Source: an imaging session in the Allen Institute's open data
# Three beats per picture: pauses and recoveries in the visual cortex of a still mouse

A briefly flashed picture can excite visual cortex twice, when it appears and when it vanishes. In this mouse a repeated picture produced three beats. One group of neurons responded at its appearance, and a second at its disappearance. Then most of the circuit paused, and the largest group rose about a third of a second after the screen had gone blank. On repeats, four neurons in five made their biggest step up after the picture was gone.

The pattern was arranged by depth, with the strongest responses to the picture's disappearance packed into a thin sheet. And its pauses may be the circuit's own: similar ones occurred on a blank screen, ran in trains during a film, and faded when the mouse moved. Against this background a change of picture stood out, because many cells that barely answered a repeated picture responded strongly to the first showing of their favourite.

## The circuit and the experiment

Primary visual cortex receives signals from the eye by way of the thalamus. Its neurons combine that input with excitation and inhibition from their neighbours, and with signals about movement and arousal. Here 3,376 neurons were followed for 75 minutes in one female mouse nearly seven months old. They lay in eight stacked planes, each 400 µm across, from 55 to 305 µm deep. Excitatory and inhibitory neurons were both labelled and cannot be told apart.

The cells carried a fast calcium sensor, jGCaMP8s, tethered within the cell body, and each was sampled about 11 times a second. That is enough to separate events a quarter of a second apart. Activity is given as fluorescence in percent above a cell's baseline, and differences are given in percentage points.

The mouse was partway through training on a change-detection task. For an hour, one of eight natural images appeared for 0.25 s every 0.75 s, with grey in between. The image repeated until it was swapped for another, and licking after a swap earned water. Five minutes of grey screen came before and after the task, and a 30-second film shown ten times ended the session.

The mouse caught 82% of changes in the first 25 minutes, when it also licked at about 22% of repeats. In the last 15 minutes it caught only 11%. It fidgeted on its wheel during about a third of the flashes but walked for just 3% of the task.

## Most neurons rise after the image has gone

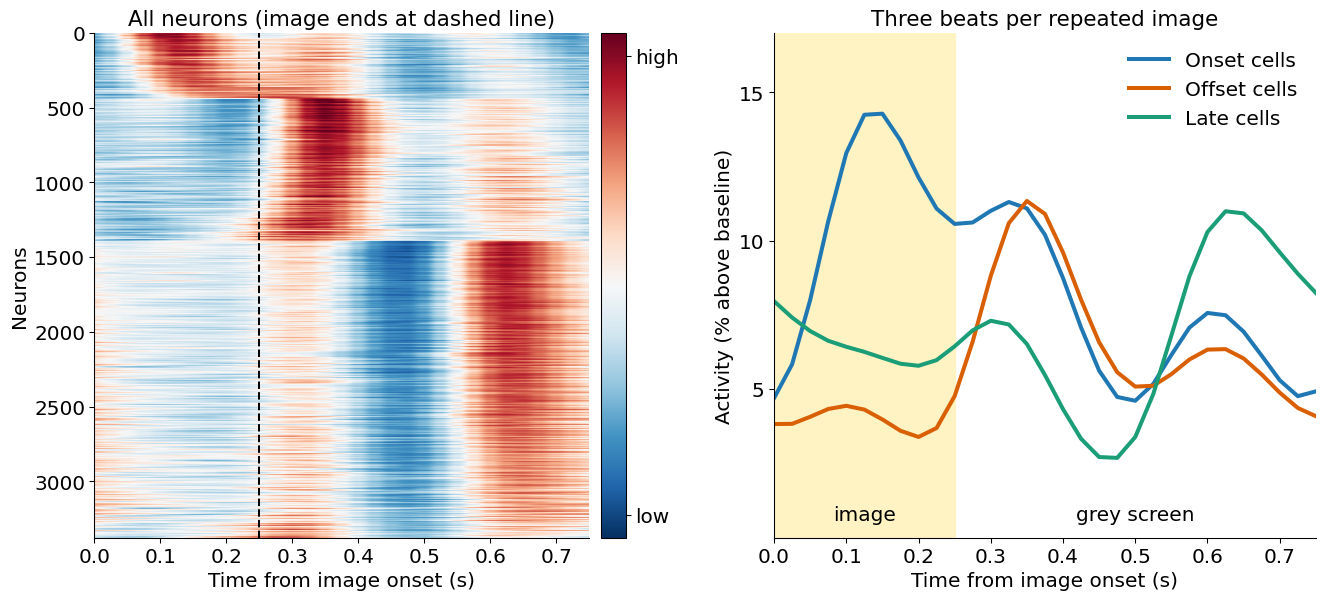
On repeated images, the population peaked about 0.11, 0.34 and 0.61 s after image onset. The first peak was faint in the overall mean, about half a point. The three beats were led by different cells. In the figure each row on the left is one neuron, scaled to its own range, and the curves on the right are group averages.

Averaged over the eight images, 12% of neurons made their largest upward step at image onset, 24% just after image offset, and 57% late in the grey interval. The remaining 8% had no reliable step. Call the three groups onset, offset and late cells. Of the cells with a reliable step, 92% fell into the same group in alternate minutes of the task, where chance would give 46%. The glow of surrounding tissue does not explain the groups: with all of it subtracted, the shares were 13%, 22% and 51%.

The beats grew less selective as they went. Among clearly responding cells, the typical onset cell gave at least half its best response to two of the eight images. The typical offset cell did so for three, and the typical late cell for six. The first two beats therefore look like responses to particular patterns arriving and leaving, while the third looks like something that happens to the whole network. The groups are habits rather than cell types: judged by the best image for each beat, the shares were about 27%, 33% and 40%.

## The third beat is mostly a release from suppression

Just before the late beat came a pause, deepest about 0.49 s after image onset. Activity fell reliably into this trough in 75% of neurons, or 63% with the surrounding glow fully subtracted.

On average, the late cells then climbed back only to the level they held with no images at all. In the last three minutes of the task they sank to 4.6% above baseline in the trough and recovered to 11.5%. In the following three minutes of plain grey they averaged 11.3%. What looks like a delayed response is thus mostly background activity resuming after an interruption.

The stream of images redistributed activity while changing its mean by less than two points. At both the start and the end of the task, 12% of neurons were clearly less active during a minute of images than during the adjacent minute of grey, and 11% were clearly more active. About 2% met such a criterion at arbitrary times. The mouse fidgeted more during the images, but similar shifts in fidgeting alone gave only 3–4%. Three quarters of the suppressed neurons were late cells, yet most late cells were only interrupted, not lastingly held down.

A likely mechanism is that each image drives a selective minority, which recruits inhibition onto the rest. A brief withdrawal of thalamic input could also produce the pause. Calcium signals cannot distinguish added inhibition from lost excitation.

## Strong offset cells form a thin sheet

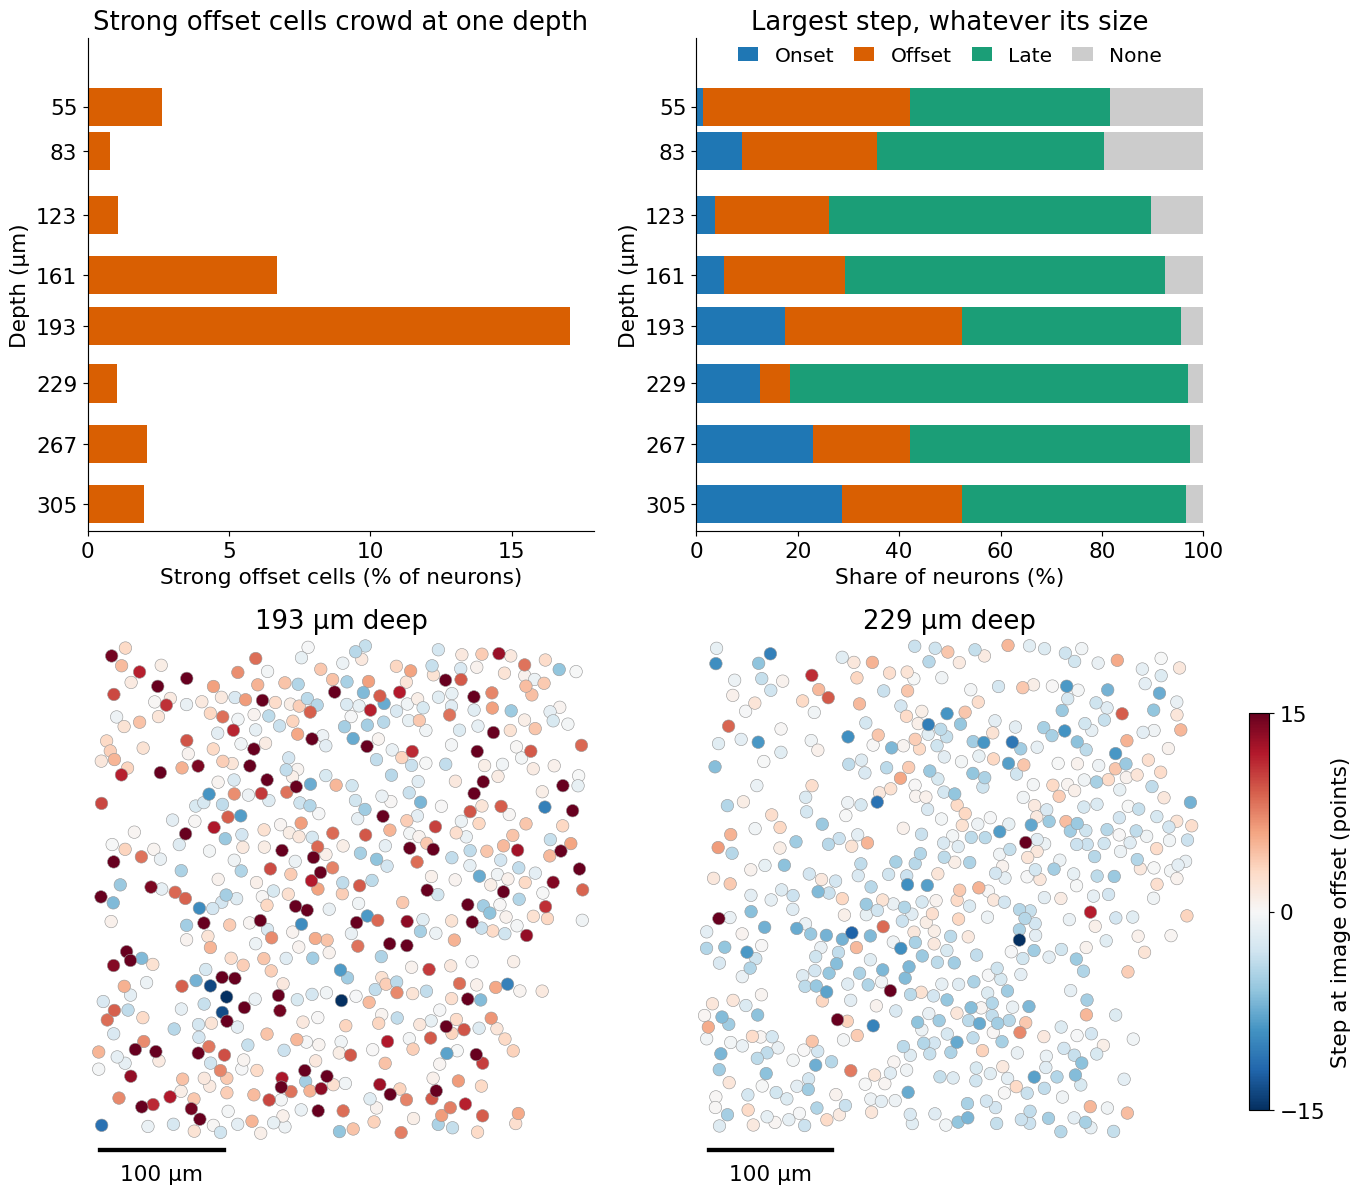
The most unexpected result is anatomical. At 193 µm, 98 of 562 neurons (17%) stepped up by more than ten points when the image vanished. Just 36 µm deeper, only 6 of 562 (1%) did so. The share was 7% at 161 µm and under 4% in every other plane. In the maps each dot is a neuron, red if it rose at image offset and blue if it fell.

The contrast held for each of the eight images, early and late in the task, in bright and dim cells, and in uncorrected fluorescence. The strong offset cells were scattered across the whole field among neighbours that did something else, which argues against light from the screen or a local optical fault.

Weaker offset cells were widespread. Counting steps of any size, offset cells made up about 20–40% of every plane except the one at 229 µm, where they were 6%. There about 80% of neurons were late cells, the highest share at any depth, and 45% fell reliably at image offset. Onset cells made up under 10% of the upper four planes, 13–17% of the next two, and 23% and 29% of the two lowest.

Other work has found that visual responsiveness rises with depth from layer 2 to layer 4 (O'Herron and colleagues, 2020, eNeuro). The switch between 193 and 229 µm is more abrupt than such a gradient. One guess is that the planes cut through sublayers with different shares of direct thalamic input and local inhibition. Which layers they are is uncertain. The nominal depths suggest mostly layer 2/3. Yet cell bodies were small and crowded from 123 to 229 µm, about 10.5 µm across, and larger and sparser below, at 12–13 µm. That could mean the lower planes reach deeper layers than their depths imply.

## Small movements flatten the rhythm

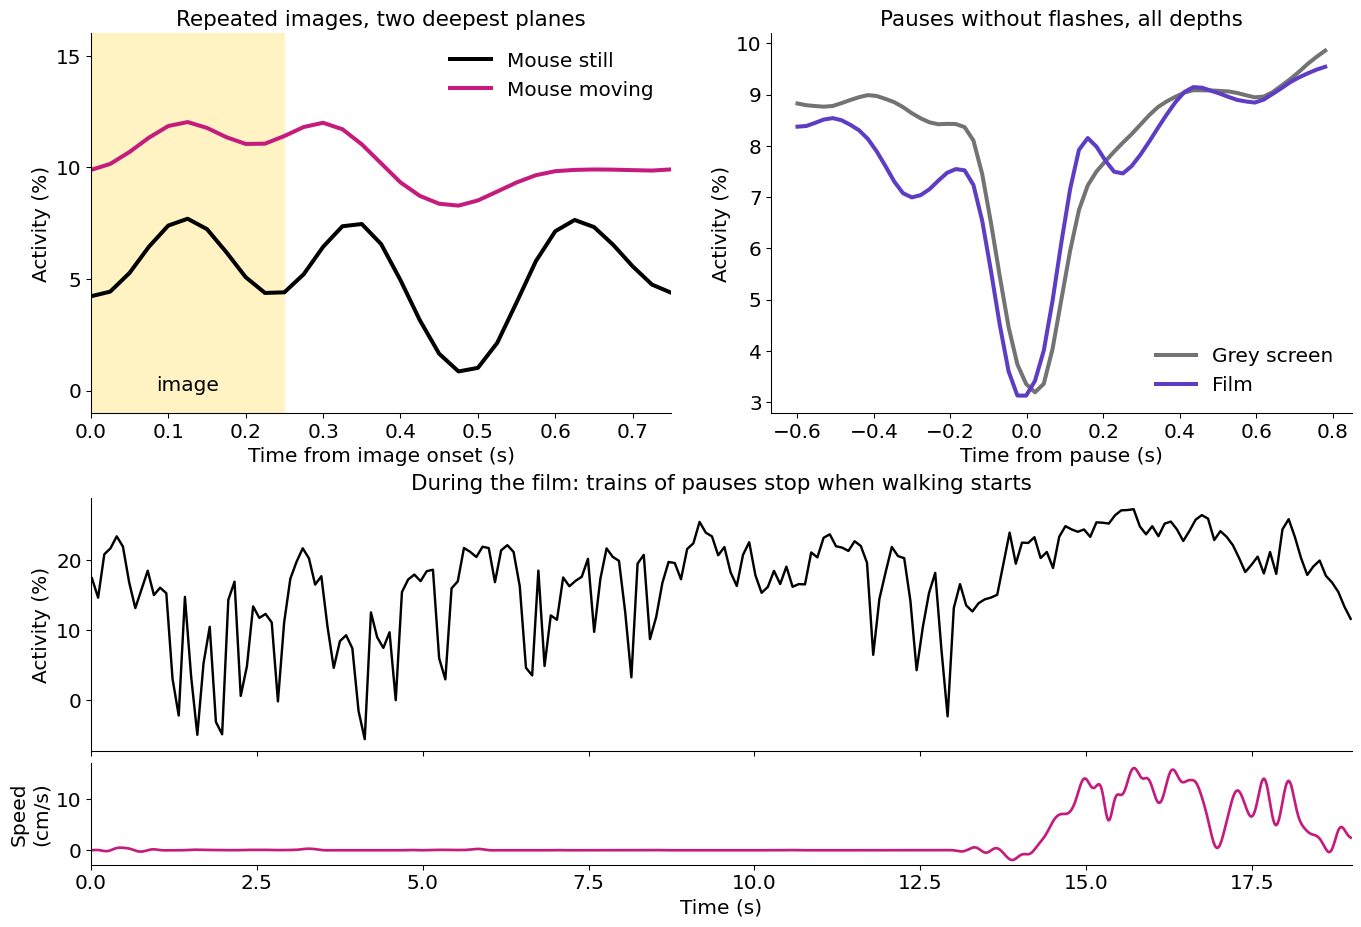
Three beats in 0.75 s make a rhythm of 4 cycles per second. It was plain in the two deepest planes, shown at the upper left of the figure. Its amplitude there was 2.1 points when the mouse was still and about 0.5 points when it moved the wheel. These movements were slight, typically about 1 cm/s. Movement raised activity in the deep planes, though not the upper ones, and filled in the troughs. Shaking of the brain is therefore an unlikely source of the rhythm.

The beats were not equally vulnerable. The onset cells' step was preserved, at 8.7 points in stillness and 10.1 with movement. The strong offset cells' step shrank from 20 to 14 points, and the late cells' step more than halved, from 8.2 to 3.7. The arrival of an image was signalled in either state, while its aftermath depended on what the animal was doing.

The rhythm also grew as the hour passed. In still periods alone, it rose from 1.7 points in the first 20 minutes to 2.4 in the last 20. It was already present while the mouse worked well. It was larger just before missed changes, but predicted nothing once time in the session and movement were allowed for. Falling arousal is a plausible cause of the growth, but pupil size was not available, and arousal cannot be separated from satiety or accumulated exposure.

## The circuit also pauses without flashes

On the steady grey screen, the deep planes dipped abruptly 162 times in about ten minutes. These spontaneous pauses lasted about 0.2 s and lowered mean activity across the planes by 5.6 points. Averaged over pauses, 90% of the other neurons dipped too. Of the pauses, 94% came while the mouse was still, which it was for 74% of that time. They were twice as frequent after the task as before it, largely because the mouse then moved less.

During the film, pauses came in loose trains, most often about 0.28 s apart, or roughly 3.5 per second. They occurred 69 times a minute in stillness and 8 times a minute during the few bouts of walking. The film did not dictate their timing: the rhythm's peaks and troughs were uncorrelated between showings (correlation −0.01). Under the flashing images, the still mouse's cortex paused 125 times a minute, now at fixed moments in the image cycle.

Spontaneous and evoked pauses shared part of their cellular pattern. A neuron's recovery from a pause on grey correlated with the size of its late beat in the task (0.34, and 0.44 for pauses in the film). It was essentially unrelated to the size of its onset or offset step. The match is modest, and was faint for pauses before the task.

Voltage recordings in other mice have shown waves at 3–7 cycles per second that arise in visual cortex at stimulus offset and probably involve the thalamus (Haziza and colleagues, 2025, Cell). A similar rhythm is evoked by familiar stimuli (Gao, Lim and Chubykin, 2021, Journal of Neuroscience). The pauses here may be the same phenomenon, seen in the output of thousands of cells. On this reading, visual input makes a resting thalamus and cortex prone to oscillate, and the flashes set the timing.

Two facts limit that reading. Image onset and offset are themselves 0.25 s apart, so the task would impose some rhythm at this frequency on any circuit. And after the very last image, the deep planes paused, recovered and did not go on ringing. The best evidence for an internal rhythm comes from the film.

## A changed image reveals the late cells' preferences

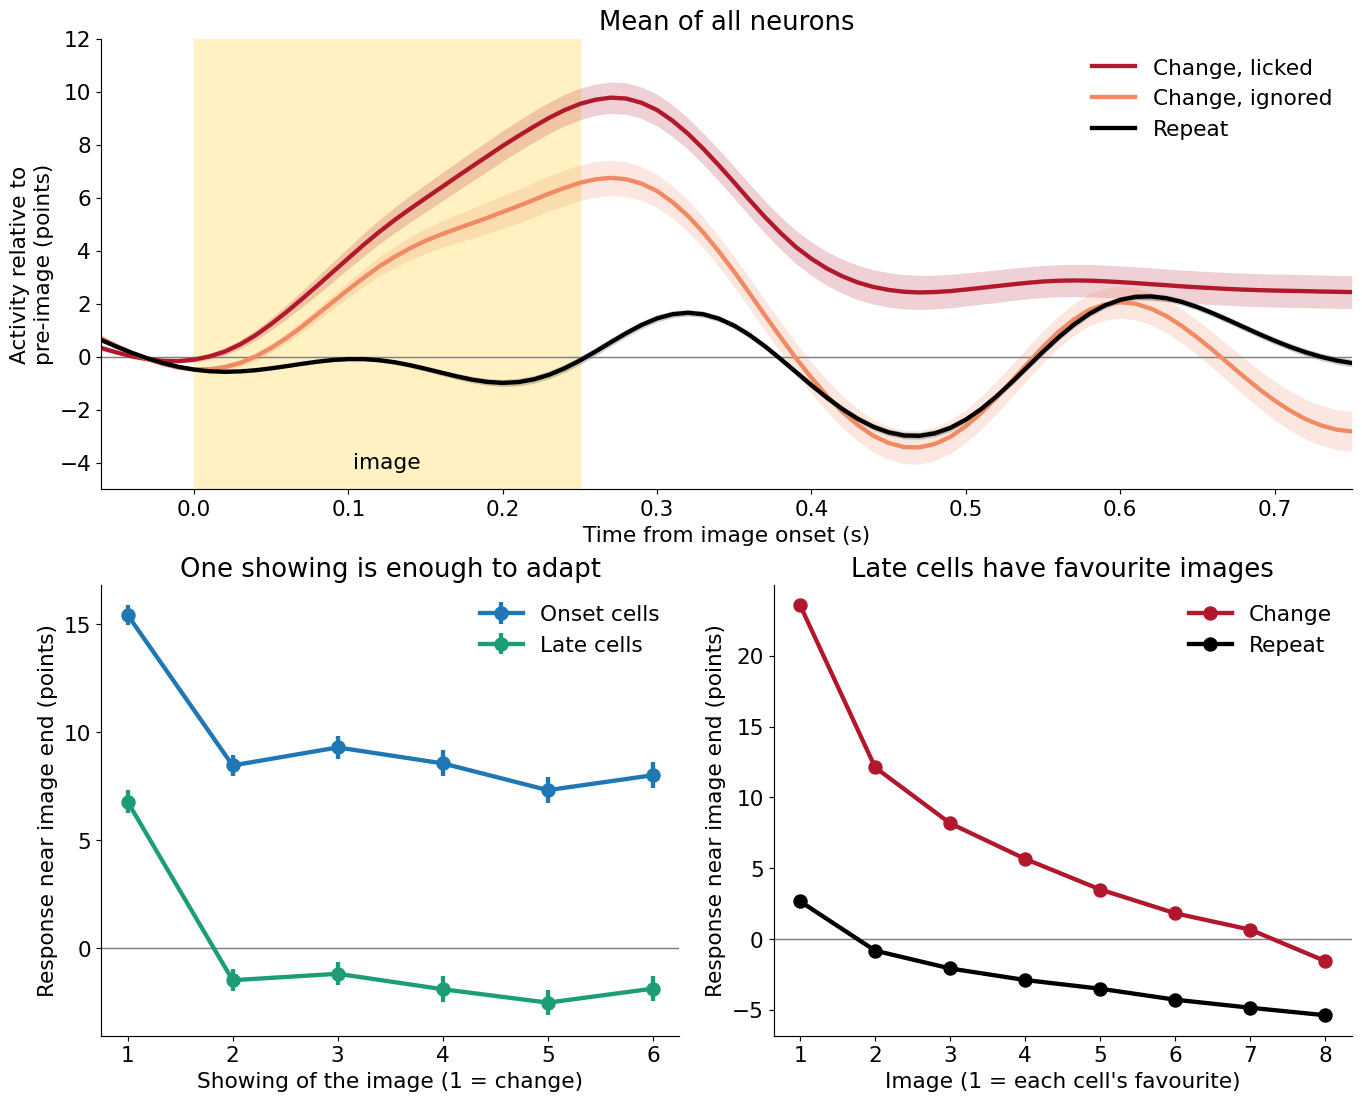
Near the end of a repeated image, mean activity was about half a point below its level before the image. On the 238 changes it was up by 6.9 points. The difference emerged within 0.1 s of onset, peaked near 0.25 s, and appeared for all eight images. In all, 32% of neurons responded reliably more to a change than to the preceding repeat, and only 0.2% responded less.

Onset cells simply responded more, with about 15 points on the change and 8 on the next showing. The late cells' average switched sign, from +6.6 to −1.6, and being so numerous they supplied most of the extra activity. The plane at 229 µm, richest in late cells, had the largest change signal: 13 points above the preceding repeat, against 6–9 elsewhere. The strong offset cells peaked no higher after a change than after a repeat.

Late cells did not all rise together. On average, a change to a late cell's favourite image, identified on separate trials, raised it by 24 points, while its two least favoured images gave about zero. Once repeated, the favourite gave only 3. For any one image, a fifth of all neurons supplied about 60% of the extra activity. Many late cells are thus selective neurons whose response nearly vanishes with repetition. Neurons lastingly suppressed by the image stream gained no more from a change than others did.

Nearly all the adaptation took place between the first and second showings. The change signal needed neither licking nor reward. It was still 5.1 points on 98 changes during which the mouse neither licked nor moved.

Modelling of this task suggests that short-lived weakening of recently used synapses can serve as the memory of the previous image (Hu and colleagues, 2021, PLoS Computational Biology). That would fit here: a late cell may fire when its favourite image arrives through rested synapses, but not through adapted ones. Total activity would then offer downstream areas a rough signal of change, whichever image was shown. Nothing in these data requires an explicit prediction of the next image.

## The change signal tracks the response, while image identity survives regardless

The population rose by 8.2 points on changes that the mouse answered and by 5.5 on those it ignored. This was measured before the first lick, which typically came at 0.45 s. The gap remained after allowing for time in the session, image and wheel movement (p < 0.01), and it was similar on trials when the wheel was still. Repeats that drew a mistaken lick also carried a small rise, about 3.5 points against roughly zero for those that did not.

A larger surge may make a lick more likely. Equally, arousal or preparation to lick may feed activity back into visual cortex. Ignored changes produced a bigger surge than mistaken licks did, so no fixed threshold on this signal explains the behaviour.

When the mouse all but stopped responding, its cortex had not stopped seeing. In the last quarter of an hour, the onset beat of a single flash still identified the image 99% of the time, on trials not used to learn the patterns. The lapse more likely lay in motivation, or in circuits downstream.

## A few unusual cells

At the broad end of a continuum of tuning, 44 neurons (1.3%) responded strongly to a change into at least seven of the eight images. They averaged 31 points on changes and about 4 on repeats, and still gave 26 on changes that the motionless mouse ignored. No cell met the same standard on the flashes preceding a change. They occurred at every depth, most often at 267 µm. Such breadth would suit inhibitory neurons that pool many differently tuned neighbours, but their identity is unknown.

The strongest offset cell, at 193 µm, shows how specific a response to disappearance can be. It jumped by about 210 points when one image vanished and by less than 10 for two others. The jump was about as large on that image's first showing as on its repeats.

The oddest neuron lay at 55 µm, in the sparsely populated top of the cortex. About two seconds after the last image it switched on, and it stayed on through the whole five minutes of grey, at 2.4 times its fluorescence late in the task. No other cell exceeded about 1.6 times. It fell quiet within seconds of the film's start. Yet it had been quiet on the same grey screen before the task, so blankness alone did not drive it. It may be an inhibitory cell that needs both an empty screen and a particular internal state. That is a guess from one episode in one cell.

## What this adds up to

In this mouse, a repeated image excited a selective minority and interrupted the ongoing activity of the majority. A changed image briefly excited many more cells, each according to its own preferences. Both effects varied with depth, and the pauses were deepest when the animal kept still. One session cannot say whether training produced this arrangement, or whether the sheet of offset cells recurs in other animals. It does show that the grey interval between images is far from a resting baseline: for most of these neurons, it is when the largest swings on repeated images take place.

